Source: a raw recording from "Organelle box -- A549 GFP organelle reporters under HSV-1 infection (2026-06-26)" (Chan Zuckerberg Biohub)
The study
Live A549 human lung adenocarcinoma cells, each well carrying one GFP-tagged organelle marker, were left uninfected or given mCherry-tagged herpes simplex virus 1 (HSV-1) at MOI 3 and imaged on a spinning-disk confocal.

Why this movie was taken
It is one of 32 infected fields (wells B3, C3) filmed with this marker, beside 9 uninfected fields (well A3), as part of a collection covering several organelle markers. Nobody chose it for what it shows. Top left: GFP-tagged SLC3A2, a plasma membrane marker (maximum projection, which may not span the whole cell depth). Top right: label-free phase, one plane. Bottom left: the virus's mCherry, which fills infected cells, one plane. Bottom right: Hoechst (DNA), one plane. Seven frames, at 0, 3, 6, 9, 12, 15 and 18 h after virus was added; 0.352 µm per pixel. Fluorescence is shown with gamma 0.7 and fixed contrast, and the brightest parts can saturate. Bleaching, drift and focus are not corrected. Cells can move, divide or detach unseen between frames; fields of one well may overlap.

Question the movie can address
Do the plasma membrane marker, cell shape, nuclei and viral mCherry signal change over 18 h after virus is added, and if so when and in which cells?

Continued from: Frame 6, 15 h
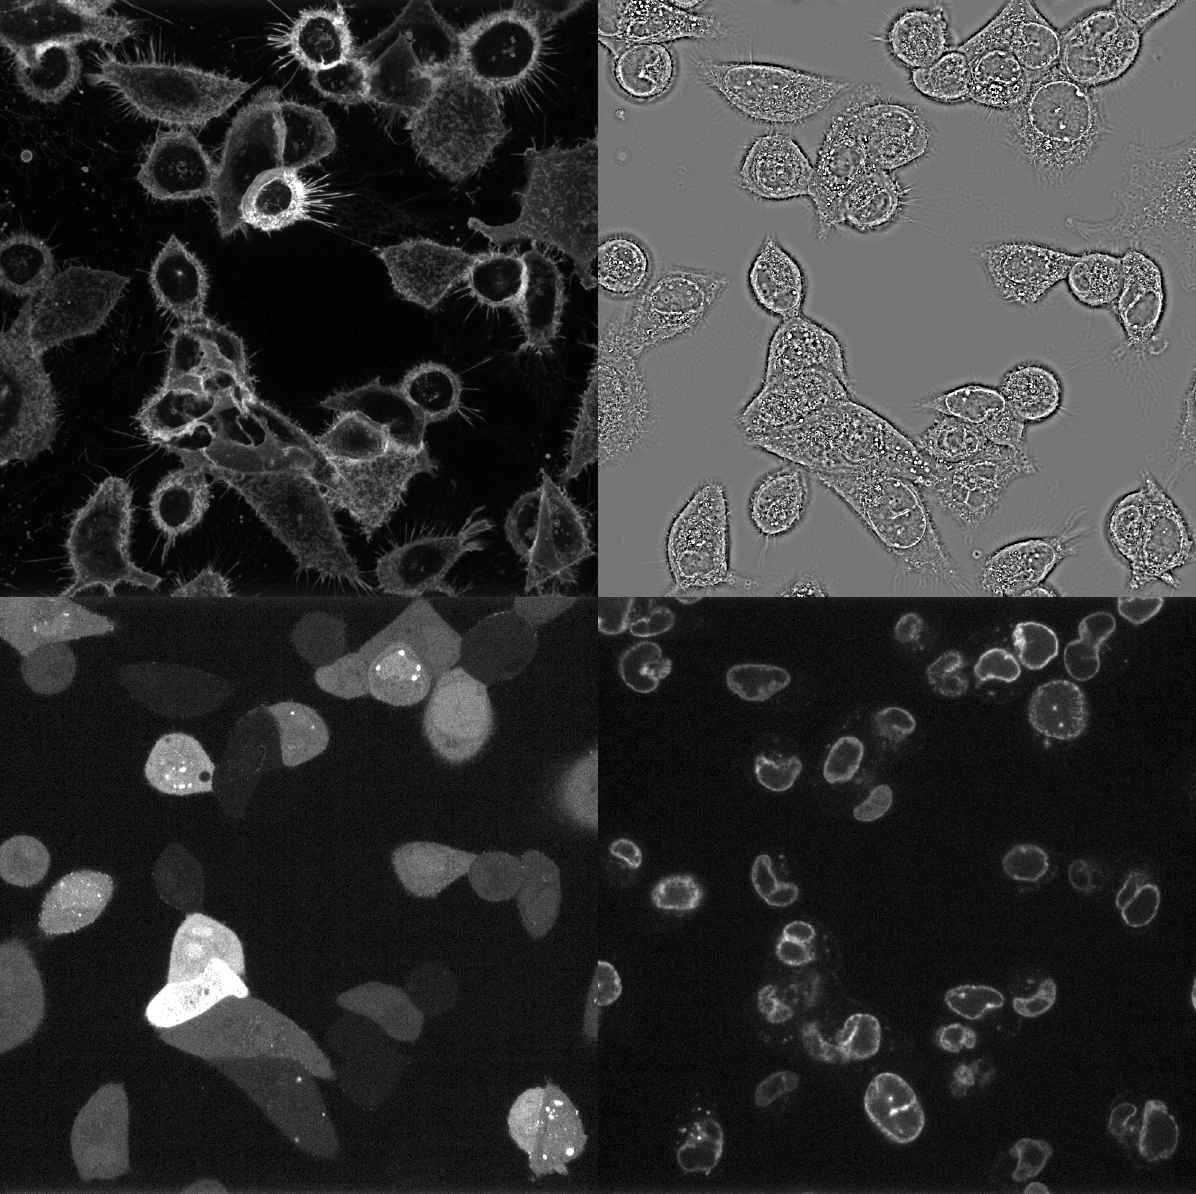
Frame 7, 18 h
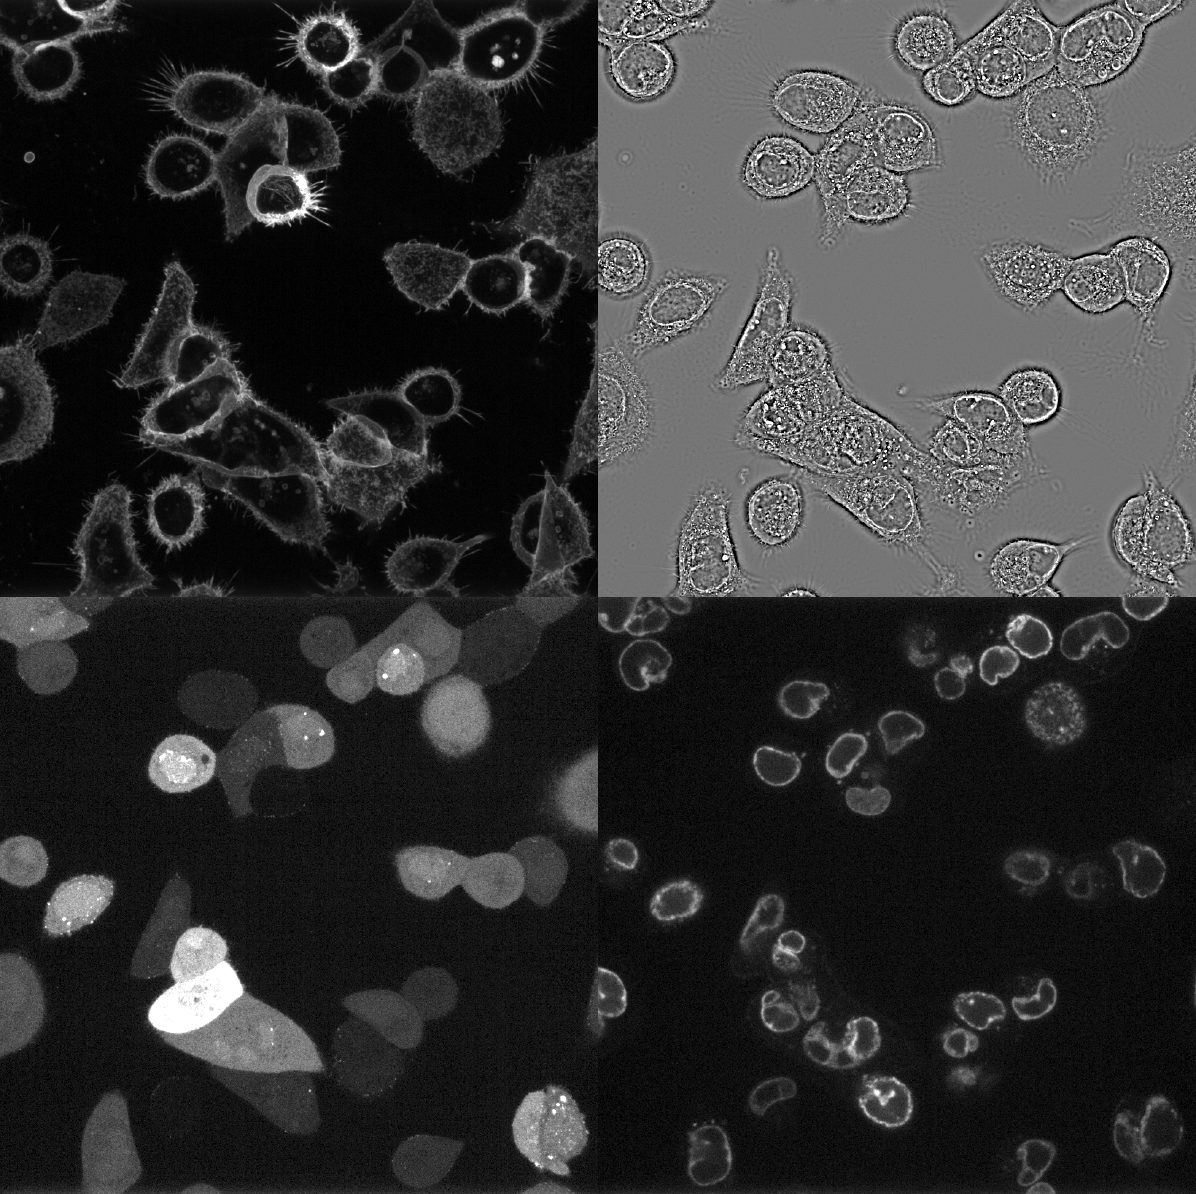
More cells enter reporter expression while early ones accumulate mCherry in their nuclei. The formerly flat upper-left cell has rounded against the cluster, its nucleus notched, its mCherry still faint. Round cells right of the gap and beside the lower-right cluster brighten, whereas the spindle above the bright pair spreads again as its mCherry rises, so contraction remains reversible.

In the bright cell left of the upper cluster, mCherry puncta give way to a granular mass inside the chromatin rim, suggesting that the reporter gathers in viral nuclear assemblies. The large cell below the saturated one also shows modest nuclear enrichment. Its two adjacent, rimmed nuclei now share one SLC3A2 outline and one even mCherry level, with no membrane visible between them, which strengthens the case that two infected cells fused. The rest of the sheet keeps separate outlines and sharp mCherry steps, so any fusion is local.

The SLC3A2-bright round cell remains near background with more evenly stained DNA, consistent with delayed or absent infection. SLC3A2 still outlines cells, but its projected signal per covered area is about half that at 0 h, and internal puncta are larger in several cells. Endocytosis, reduced supply or altered trafficking could contribute, as could cell height beyond the projection. The mesh has resolved into clearer borders. No lysis is evident by 18 h.

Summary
HSV-1 turns a connected A549 sheet into rounded or loosely grouped cells, each running the viral programme on its own clock. At 0 h the cells are spread, with SLC3A2 on protrusions and contacts and no detectable viral mCherry. By 3 h some contract, leaving SLC3A2-coated threads that are probably retraction fibres; by 6 h the sheet is breaking apart. Weak mCherry first appears in a few cells at 6 h, reaches many by 9 h, then climbs and recruits late cells through 18 h. Chromatin moves to the nuclear rim in many cells, clearest from 9 h, as expected if replication compartments displace it. Some cells flatten again from 12 h, so contraction is not a one-way path to death. One cell divides between 9 and 12 h, and two infected neighbours probably fuse between 12 and 15 h. SLC3A2 still outlines cells at 18 h but is dimmer, and no lysis is evident. Early viral proteins probably loosen adhesion and remodel actin, but this movie labels neither.

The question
Largely answered: all four change, but at different times and to different degrees. Shape changes first, in a subset at 3 h and most cells around the gap by 6 h. mCherry follows, in a few cells at 6 h, many at 9 h and most by 18 h. Nuclear rimming is suggestive at 6 h and widespread from 9 h. SLC3A2-covered area falls from about 90% to 37% of the field, and projected SLC3A2 per covered area roughly halves. Two uninfected fields, both from one well, instead grow from about 60% to 98% coverage, keep their SLC3A2 signal and evenly stained nuclei, and show no mCherry. Two other infected fields repeat the contraction, dimming and nuclear change. These changes therefore go with infection rather than time or bleaching, although cell height and focus still limit how much SLC3A2 loss can be claimed. The SLC3A2-bright round cell and a round cell below the bright mCherry pair remain near mCherry background at 18 h.

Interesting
1. Cells contract before detectable mCherry, and some later spread again. Early viral activity may outpace the reporter. The order is clear and uninfected cells do not do it; whether viral genes or the inoculum cause it is uncertain. Compare UV-inactivated virus and mock inoculum, then stain ICP4 alongside actin and adhesions.

2. mCherry puncta appear in one cell at 6 h, lie mostly within nuclear outlines by 12 h, and one cell carries a granular nuclear mass by 18 h. The reporter may join viral assemblies rather than simply fill the cell. Nuclear enrichment is fairly secure; its identity is not. Use z-stacks with ICP8 and capsid staining, and check the mCherry construct.

3. Two infected cells below the bright pair become one mCherry territory with two nuclei and one SLC3A2 outline. Fusion is the likeliest reading, with moderate confidence, because the event fell between frames. SLC3A2 is itself a candidate modulator: CD98 heavy chain is linked to HSV-1 de-envelopment at the nuclear membrane, and antibodies to it alter cell–cell fusion by other fusion proteins (PMC8146395). The brightest SLC3A2 cell also stays near mCherry background, but one cell may be chance. Image at minutes with z-stacks, count multinucleate cells, and vary SLC3A2 expression.

